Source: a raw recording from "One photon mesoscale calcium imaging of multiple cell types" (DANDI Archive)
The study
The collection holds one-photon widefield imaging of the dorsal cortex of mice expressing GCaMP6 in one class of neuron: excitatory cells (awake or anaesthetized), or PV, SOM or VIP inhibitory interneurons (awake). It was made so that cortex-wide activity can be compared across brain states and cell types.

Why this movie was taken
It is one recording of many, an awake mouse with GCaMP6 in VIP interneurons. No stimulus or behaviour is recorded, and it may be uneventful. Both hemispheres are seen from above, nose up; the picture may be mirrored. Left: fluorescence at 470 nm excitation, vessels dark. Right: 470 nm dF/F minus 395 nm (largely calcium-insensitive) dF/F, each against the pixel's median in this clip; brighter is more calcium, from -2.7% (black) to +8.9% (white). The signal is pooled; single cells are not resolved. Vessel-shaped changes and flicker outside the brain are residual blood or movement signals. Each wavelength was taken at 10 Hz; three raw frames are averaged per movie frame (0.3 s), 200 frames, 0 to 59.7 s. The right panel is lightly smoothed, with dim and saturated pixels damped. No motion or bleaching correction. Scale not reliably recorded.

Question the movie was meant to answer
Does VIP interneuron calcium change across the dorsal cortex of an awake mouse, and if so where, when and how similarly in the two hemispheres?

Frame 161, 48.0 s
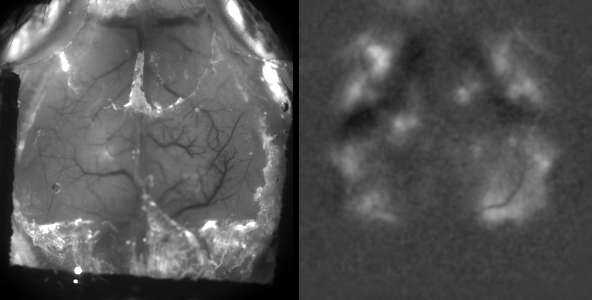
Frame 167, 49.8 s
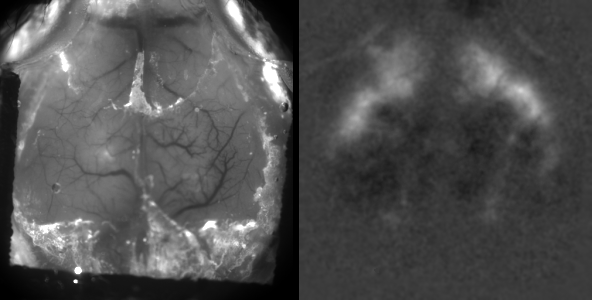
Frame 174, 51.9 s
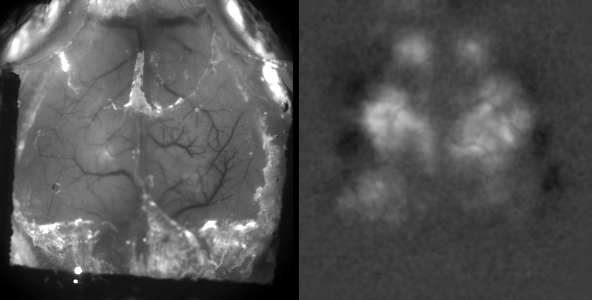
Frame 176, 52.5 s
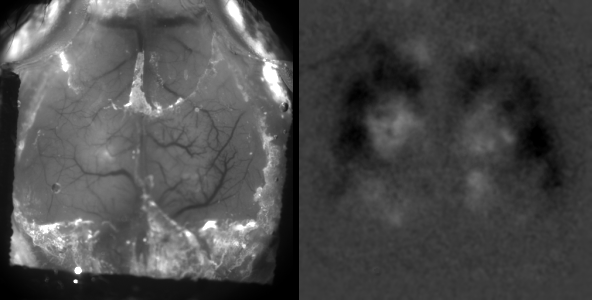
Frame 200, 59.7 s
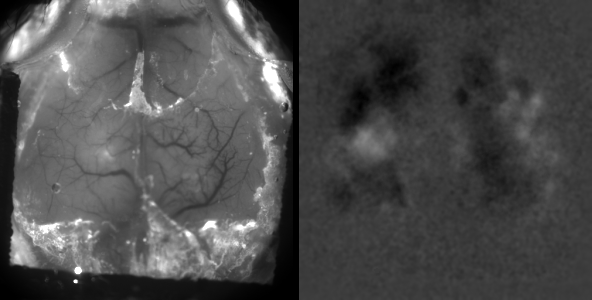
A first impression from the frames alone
A late centre-surround layout: paired active cores inside low-calcium crescents, recurring after 51.9 s. Seen: paired mid-hemisphere patches appear at 51.9 s, low crescents open around their shrinking cores at 52.5-52.8 s, and a similar layout returns at 56.1 and 57.9 s after a different map at 54.3 s. The stronger core is on one side at 52.8 and 56.1 s, but the sides are closer at 57.9 s, with the other at least comparable. I do not see an equally clear version earlier. Inference: a new behavioural or arousal state may favour one body representation while input to its neighbours is withdrawn, or lateral inhibition may act on VIP cells. Subtracting each pixel's median could exaggerate the surround.

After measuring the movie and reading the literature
Paired cortical hotspots while neighbouring areas are quiet
In one recording of one awake mouse, matching patches in both cortical hemispheres brightened in three episodes within about six seconds while neighbouring areas were low; ordinary shifts of spontaneous activity can account for this, but the cause was not tested.

Not testable here: behaviour, other runs of this mouse, and mechanism. What follows is one 60 s clip of one mouse.

Seen. In 3 episodes within six seconds (51.9, about 56 and about 58 s) paired mid-hemisphere patches of VIP calcium are brighter than a frontal-to-lateral crescent on each side. Under one rule 7 of 27 late frames and 2 of 173 earlier frames have both cores up and both crescents low, though the regions were drawn from the late frames. Vessels move under 0.06 px.

Could processing make it? Three-frame averaging and smoothing blur timing and edges but cannot make these bilateral maps. The per-pixel median sets where zero lies: with a 10th-percentile baseline the surround is near or above zero, with two other baselines it remains below at the first episode, and the core-surround contrast stays. The pattern is in 470 nm alone at the main frames, but at 52.8 s the cores are below median there and the bright left core owes much to a 395 nm dip. Pooled widefield signal cannot say which cells or depths contribute.

Is the surround pushed down by the core? Mostly not shown. Crescents fell after 11 of 25 earlier core peaks, and 4 of 6 low-crescent episodes lacked a paired core. Core and crescent are positively correlated. Against this, crescents fell after 5 of 6 late core peaks, sharply at the first, and up to 29% of right crescent pixels then went below their earlier minimum. Local competition is therefore not excluded.

Is it a new state? The clustering is consistent with one, and the late map is somewhat less well captured by early components (82% with ten) than early frames are (91%). But surrogates with the same smoothness recur as strongly, and 85% contain a comparable clustered template.

Other mice: in 4 of 5 the late map matches no better than many unrelated maps; in PV05 one frame beats all 42 comparison maps. The two other VIP mice have 0 and 1 of 200 rule-matching frames, so neither repetition nor VIP specificity is shown.

Reading: most likely one of the spontaneous bilateral sensorimotor patterns, with mid-hemisphere cortex active while frontolateral cortex is near its quiet level (0.65); a behavioural state is the main rival (0.2). Nearest paper opened is PMC7026117 on bilateral spontaneous limb and whisker motifs by voltage dye; what remains is a single VIP example. The source paper was not found. The deciding test is this template in all VIP15 runs with limb, face and pupil video.

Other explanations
1. New behavioural or arousal state after 51.9 s: about 0.2. For: 7 of 9 rule-matching frames in the last 8 s, 5 of 6 late crescent falls. Against: a different map intervenes at 54.3 s; clustered recurrence is common in surrogates (85% with at least one, 32% with as many templates as the real clip). Early components explain 53, 65 and 82% of the late map (3, 5, 10 components), below their own 69, 79 and 91% on early frames, so the late map is somewhat less typical; held-out f174-200 (0.80) is within other blocks (0.71-0.88). Untested without behaviour.
2. Lateral competition affecting VIP cells: about 0.1. For: falls at the first episode and at f61, both sides. Against: 11 of 25 earlier core peaks only, positive raw correlation, and 4 of 6 low-crescent episodes without paired cores.
3. Haemodynamic subtraction as the whole cause: about 0.03. Against: maps persist in 470 nm (r 0.94-0.97 at f174-176, f187, f194). At f177 agreement is weaker (0.83; r with 395 nm -0.35), so the late core of the first episode is partly made by subtraction.
4. Median baseline alone: about 0.02. It shifts the surround's sign but not the contrast; a single-baseline statement that the surround is suppressed is unsafe.
Motion is negligible.

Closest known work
Nearest opened: PMC7026117 (passages). Spontaneous forelimb, hindlimb and whisker motifs found by template matching, stated to be bilateral, under isoflurane and in quiet wakefulness. Same: recurring bilateral spontaneous maps of sensory areas. Differs: voltage dye, not VIP calcium; the passages read do not describe low surrounds. Left as new: an example in VIP calcium with quiet frontolateral cortex, in one clip.
PMC9683790 (passages): VIP neurons across dorsal cortex recruited by reward and punishment, modulated by arousal and running. Differs: task, two-photon and photometry, no spontaneous bilateral maps in the passages read.
PMC9687960 (passages): widefield review; lists Mohajerani 2013 on spontaneous motifs, not opened.
PMC11424404 (opened, no passage matched): VIP cells and behavioural state.
PMC3389675 (abstract only): surround suppression in visual and barrel cortices.

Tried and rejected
Default phase correlation returned exactly zero shift and was not used; a gradient fit with a positive control replaced it. First template script failed. Core-crescent lag correlation was broad and not used. My first report said no other mouse matched beyond unrelated maps; the PV05 result (0 of 42 comparison maps as good) contradicts that and it is withdrawn. Also withdrawn: that earlier crescent changes were all within 1 SEM; the right crescent rose 1.7 SEM at core peaks (+0.43, SEM 0.25). The surrogate test is conservative, comparing one template with a maximum, and phase randomisation makes the components Gaussian. The 395 nm signal was inferred as 8-bit 470 nm dF/F minus the right panel, so it is approximate.

